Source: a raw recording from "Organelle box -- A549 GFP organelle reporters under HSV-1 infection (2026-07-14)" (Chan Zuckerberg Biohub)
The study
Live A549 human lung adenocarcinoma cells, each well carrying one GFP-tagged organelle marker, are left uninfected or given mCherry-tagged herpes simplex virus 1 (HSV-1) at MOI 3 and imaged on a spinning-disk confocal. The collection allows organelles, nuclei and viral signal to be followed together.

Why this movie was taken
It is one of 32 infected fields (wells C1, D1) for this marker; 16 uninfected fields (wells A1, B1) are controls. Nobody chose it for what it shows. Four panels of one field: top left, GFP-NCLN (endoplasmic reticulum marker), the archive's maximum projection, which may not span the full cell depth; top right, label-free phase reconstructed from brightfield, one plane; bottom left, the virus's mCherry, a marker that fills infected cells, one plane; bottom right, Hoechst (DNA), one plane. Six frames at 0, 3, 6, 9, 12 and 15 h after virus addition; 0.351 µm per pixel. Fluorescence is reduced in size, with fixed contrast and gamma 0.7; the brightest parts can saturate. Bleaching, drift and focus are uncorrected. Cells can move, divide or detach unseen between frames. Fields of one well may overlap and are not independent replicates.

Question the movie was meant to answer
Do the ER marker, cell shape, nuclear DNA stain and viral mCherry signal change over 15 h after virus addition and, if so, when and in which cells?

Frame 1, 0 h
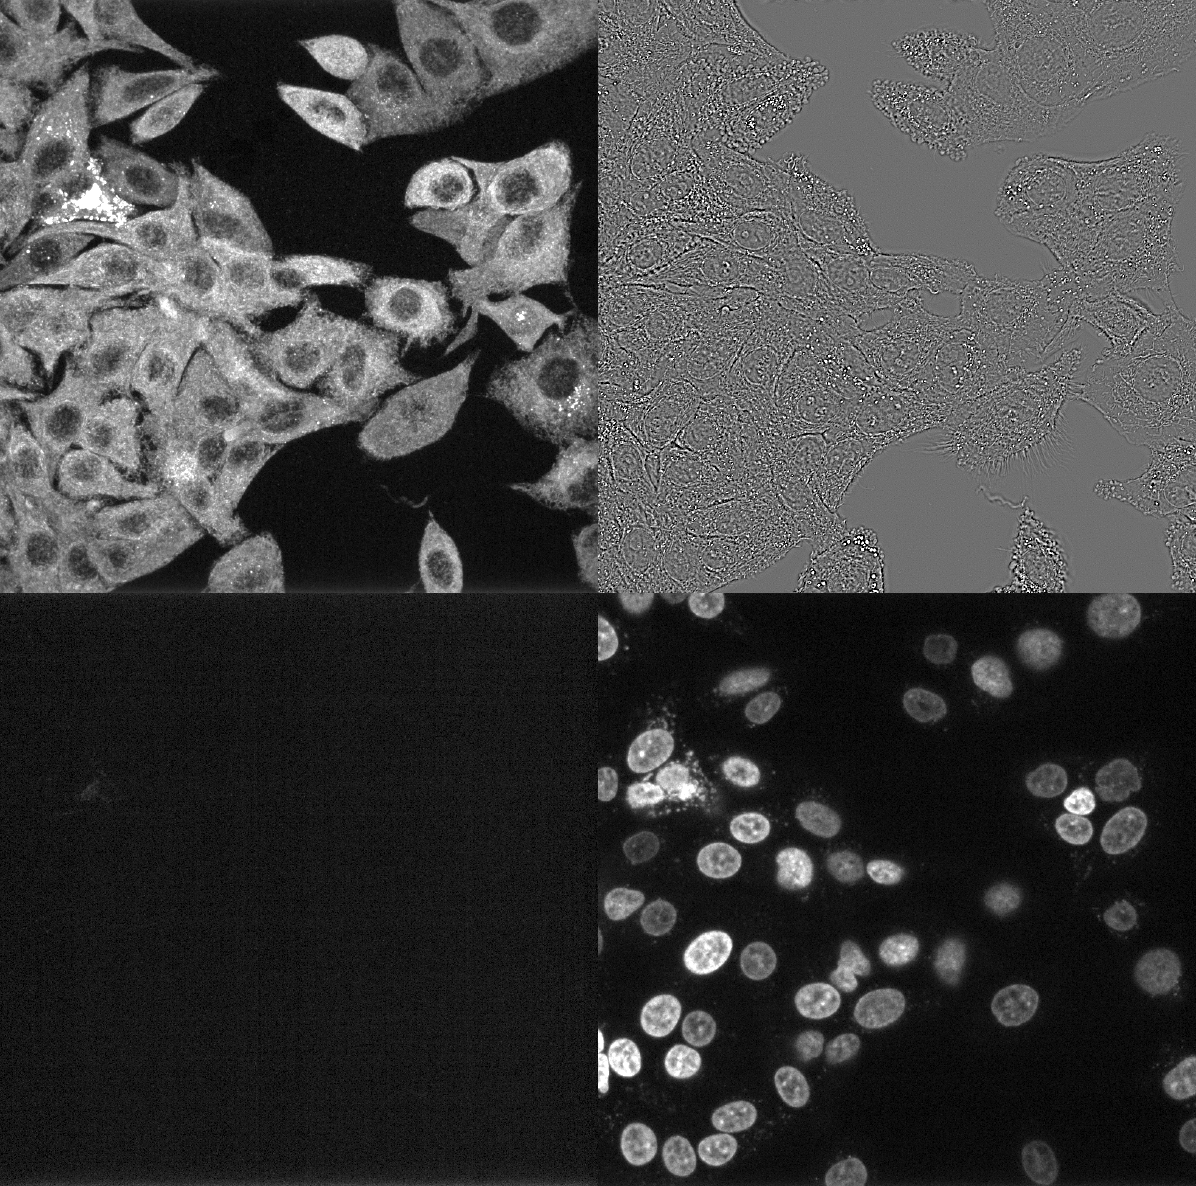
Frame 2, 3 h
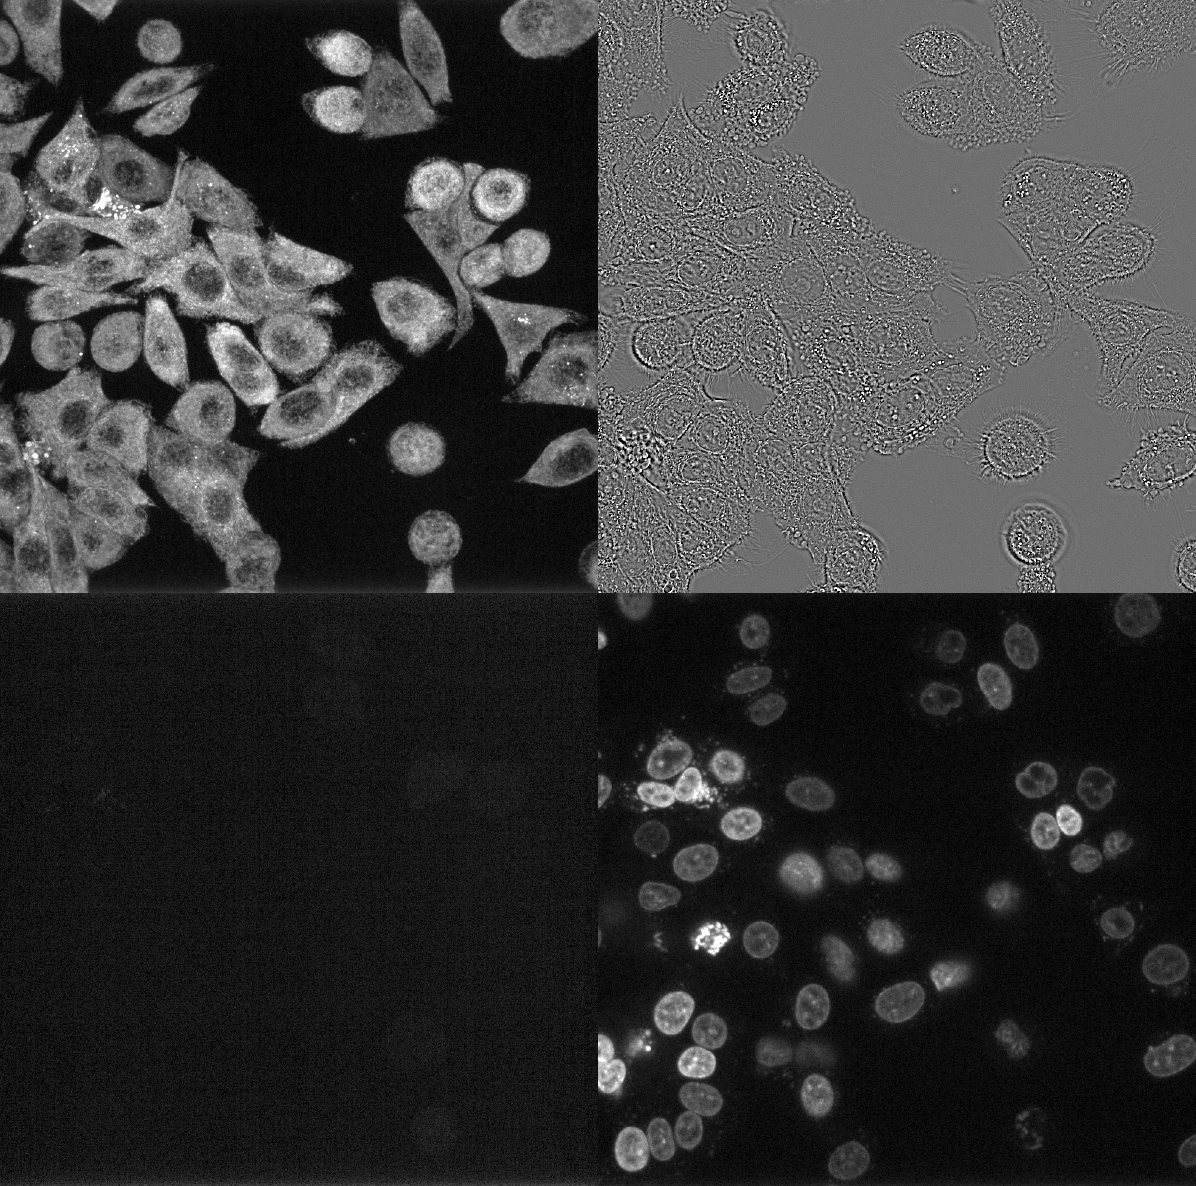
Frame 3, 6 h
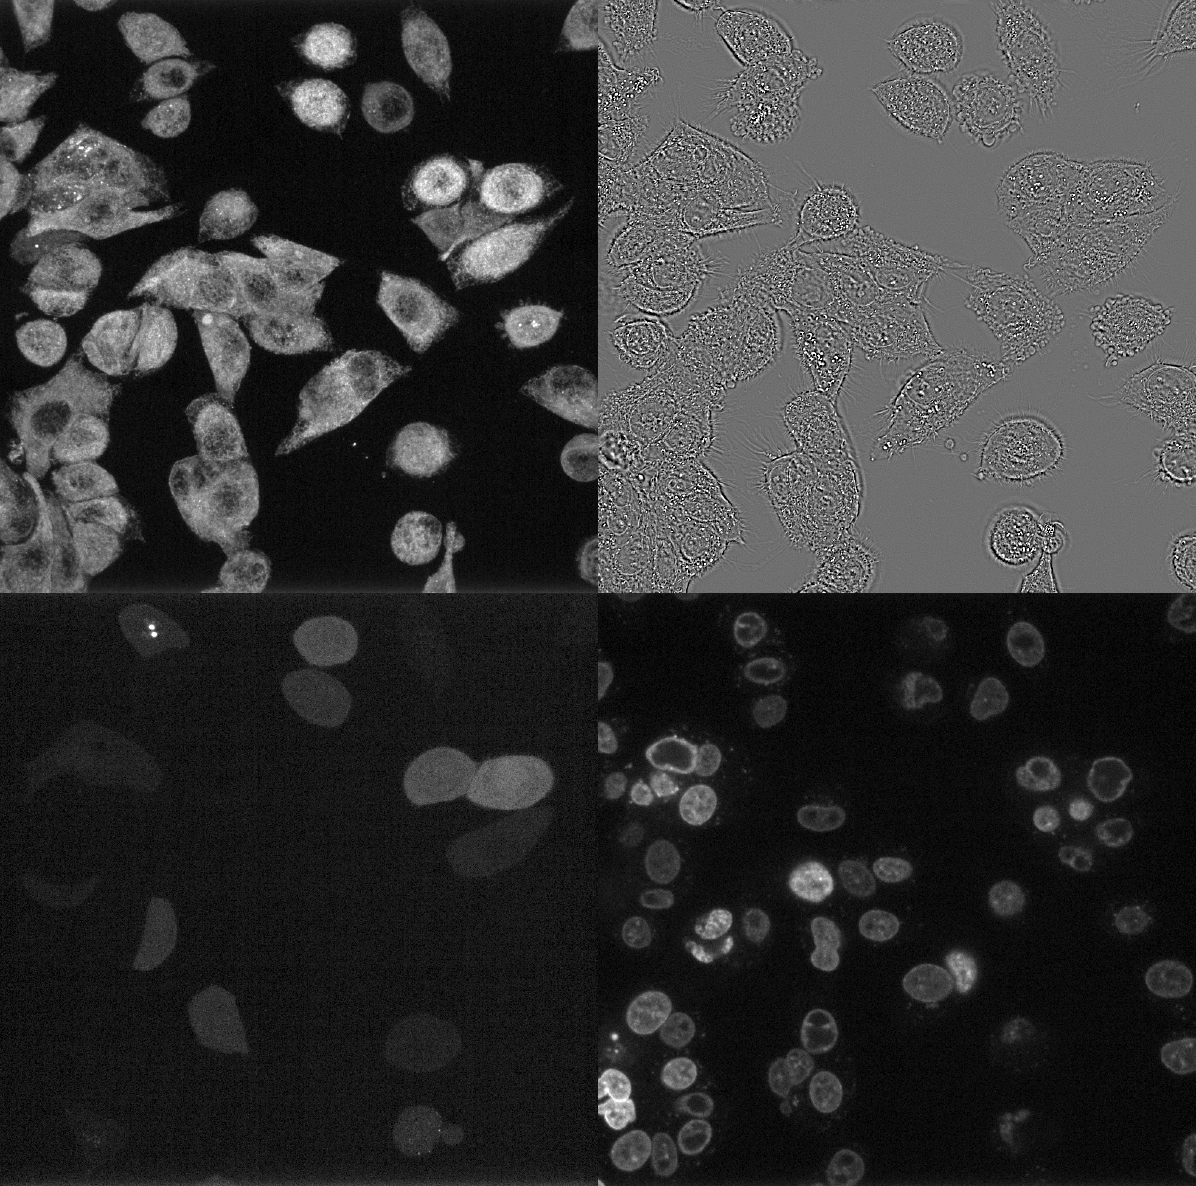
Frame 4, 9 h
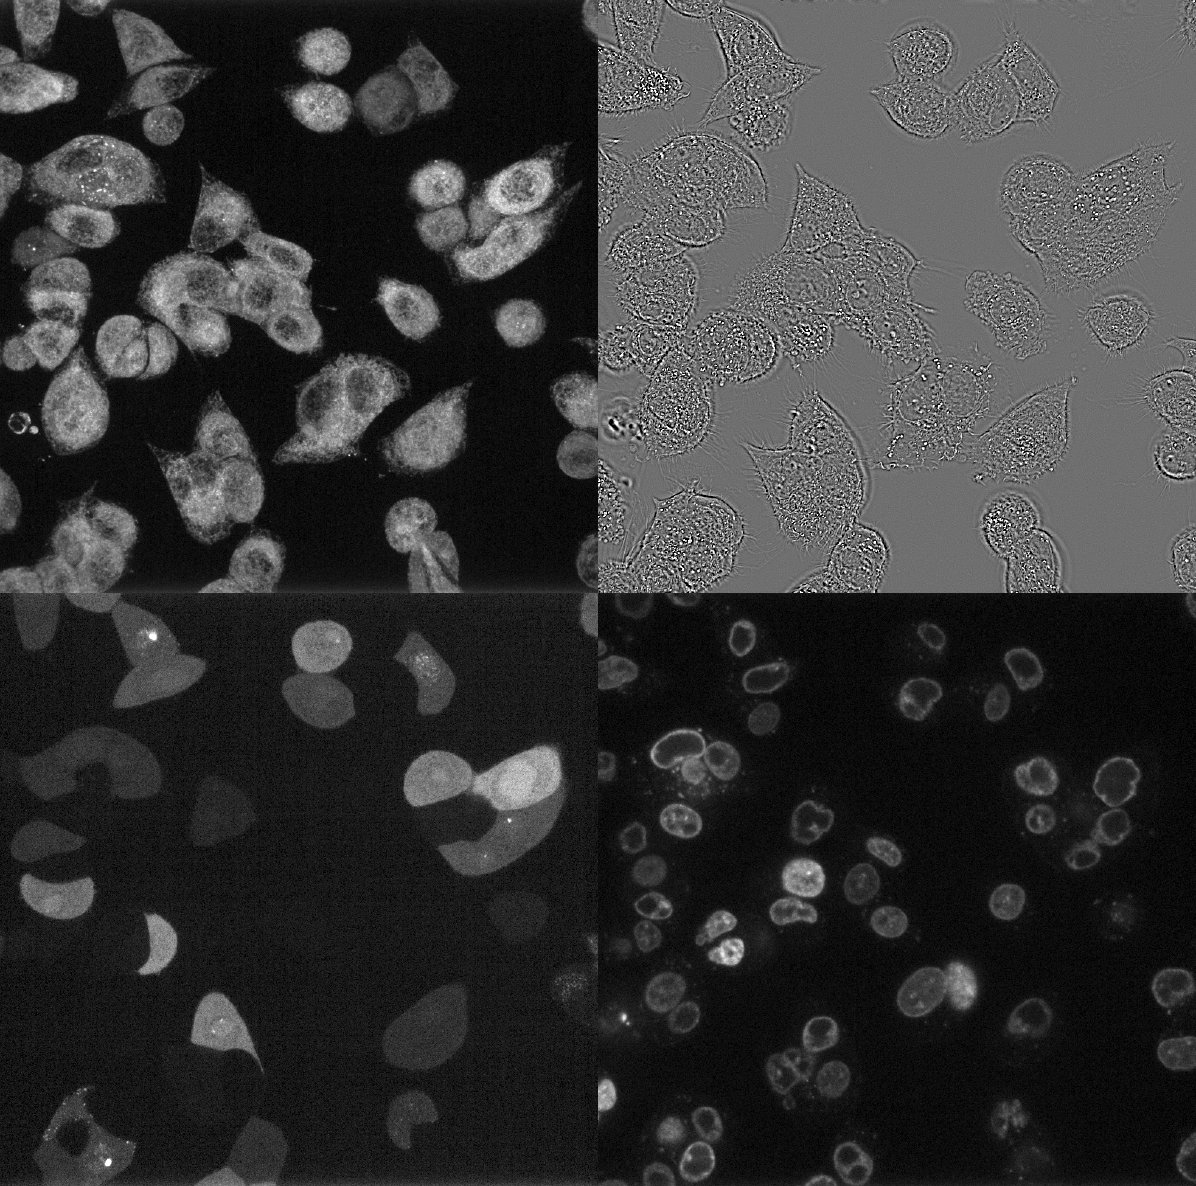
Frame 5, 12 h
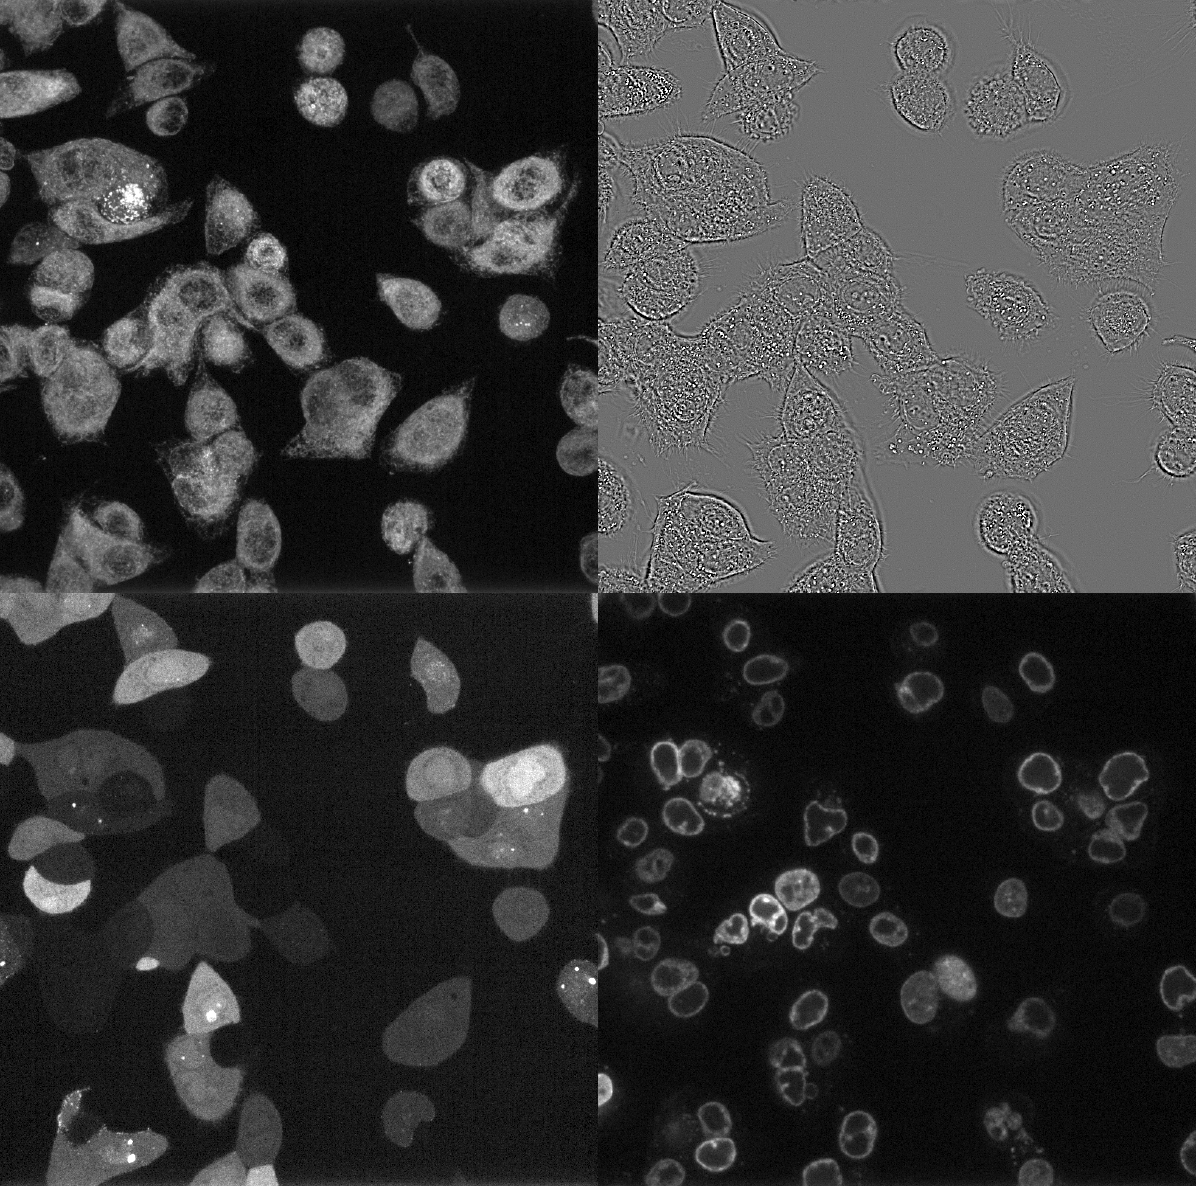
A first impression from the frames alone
Shape loss precedes reporter expression and partly reverses while infection advances. Seen in frames: many cells retract by 3 h, when mCherry is barely detectable, and several mCherry-dark cells become knobbly balls by 6 h. The lower-right ball later re-spreads into a teardrop while its mCherry rises. According to the notes, cover falls from 67% to 53% by 3 h, while uninfected fields gain cover. Established: HSV-1 cytopathic rounding is usually treated as a consequence of viral gene expression. Inference: an early, transient, population-wide contraction could come from entry signalling, tegument proteins, or something in the inoculum, and may be separate from later cytopathic change. Reporter lag is the simplest alternative.

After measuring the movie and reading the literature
Some cells round up before viral reporter shows
After herpes simplex virus is added, lung cells pull in and some round up hours before the virus's red reporter can be seen in them; a few later flatten or lengthen again, but the covered area as a whole does not recover.

No movie here can say why the cells contract: mock inoculum, immediate-early markers, blocked entry and fine time sampling are all missing. What can be checked is order of events.

HSV-1-exposed A549 cells lose footprint early. Cover in the main field drops from 69 to 55% by 3 h and 44% by 6 h. It falls in 4 of 4 infected movies (two wells) and rises in 2 of 2 uninfected ones. Cover per detected nucleus also falls by 3 h in three of the four, but not in C_1_14; by 9 h it is down 22-41% in all four. Nuclear counts dip in three of four, so loss or focus contributes.

The reporter is nearly absent at 3 h by a 4 SD cut, yet a more sensitive average finds a trace in three of four infected movies. Only C_1_8 loses cover (7.8 points) with none measurable. The first reader's key example, the lower-right ball, is already red at 3 h: 3.6 grey levels against at most 2.1 in blank discs. It does not show shape loss before expression. Of nine hand-picked rounders, two were positive when first round, one was ambiguous (checks differ), and six were dark. One of the six, d, lies near the detection limit. All nine later turned red.

Reversal is rare. The lower-right ball grows from 387 to 647 µm² between 6 and 9 h while its mCherry rises. Three others re-spread or elongate by eye, one of them with only a modest measured area gain; five of nine stay round. Cover does not recover in any infected movie. "Transient, population-wide contraction" is therefore not supported.

Projection is unlikely to create the effect: the phase panel shows the same balls and controls move the other way. An ER marker can miss thin margins, and single-plane mCherry can under-read tall cells, so "dark" means undetected, not unexpressed.

My inference is ordinary HSV-1 retraction ahead of a dim, variable reporter. Reporter onset spread of over 3 h is published (PMC5671993). Rounding is known HSV-1 cytopathic effect, opposed by pUL7-pUL51 at focal adhesions (PMC5215335). The nearest live study saw HSV-1 CPE from 8-10 h and early contraction-recovery only in vaccinia (PMC6249643). Against me stands cell a, round but dark and without a clear Hoechst rim at 6, 9 and 12 h, which suits a bystander or inoculum effect as well. What remains new is small: the order of events in six chosen cells and re-spreading in a few. No source paper was found.

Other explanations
1. Entry, tegument or glycoprotein contraction before new viral gene expression (about 0.08). For: C_1_8 cover loss at 3 h without reporter. Against: loss runs on to 9-12 h, faint reporter exists at 3 h in the other three infected movies, and no early-gene marker exists here.
2. Inoculum, handling or secreted factors acting on cells not yet infected (about 0.12). For: controls are described only as uninfected, mock treatment is not stated; cell a is dark and round for three frames before turning red. Against: loss is sustained, with no recovery.
3. Mitotic rounding as the general cause (about 0.02). For: cell e, round at 3 h, had condensed or patchy DNA. Against: the nine tracked cells did not visibly divide at this sampling, and controls with mitoses gain cover.
4. Projection, focus or threshold (about 0.03). An ER marker may leave thin cell margins, and a projection not spanning the cell could miss them; background is higher at 0 h (13.5 against 9.2). Phase shows the balls independently, three thresholds agree and controls move the other way. mCherry is one plane, so tall balls could be under-read, which favours reporter lag.
5. Detachment or nuclei leaving the plane: contributes, since nuclear counts dip about 10-18% by 6 h in 3 of 4 infected movies; it does not explain the fall in cover per nucleus by 9 h.

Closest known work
Nearest: PMC6249643 (opened, passages). Live holo-tomography: HSV-1-GFP at MOI 10 in HeLa shows CPE from 8-10 h, without volume oscillations; vaccinia shrinks early (about 100 min) and recovers. Same: live infected-cell shape. Differs: another cell line, volume not footprint, and after 0 h its HSV images start at 8 h, so a 3-6 h event could be missed.
PMC5671993 (opened, passages): HSV-1 CMV-promoter mCherry in Vero, MOI 5; onset mostly 100-300 min with over 3 h spread. Same: asynchronous reporter. Differs: no shape in the passages read.
PMC5215335 (opened, passages): pUL7-pUL51 localises to focal adhesions and maintains attachment; mutants round faster. Same: rounding is normal HSV-1 CPE. Differs: fixed cells, no re-spreading in the passages read.
PMC2882321 (opened, passages): ICP0 dismantles microtubules; tagged ICP0 is nuclear at 3 h. Differs: no cell-area time course in the passages read.
Left as new: only the detail that, in A549, 6 of 9 chosen cells were round before detectable reporter and 1 measured (plus 3 by eye) re-spread or elongated while expressing.

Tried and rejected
Strict circular-cell detection: 0-3 cells per frame and no mitoses in controls, so its zero in controls proves nothing. Nucleus-seeded watershed: failed in islands and at 0 h; its median areas show no consistent infected-control difference and were not used. Connected-component tracking of the bottom ball merged with neighbours. Cell e was inspected and set aside because of condensed or patchy DNA at 3 h. The first reader's 67 to 53% cover drop was reproduced at threshold 40 (67.4 to 52.7%). Hoechst-rim timing was judged by eye only.

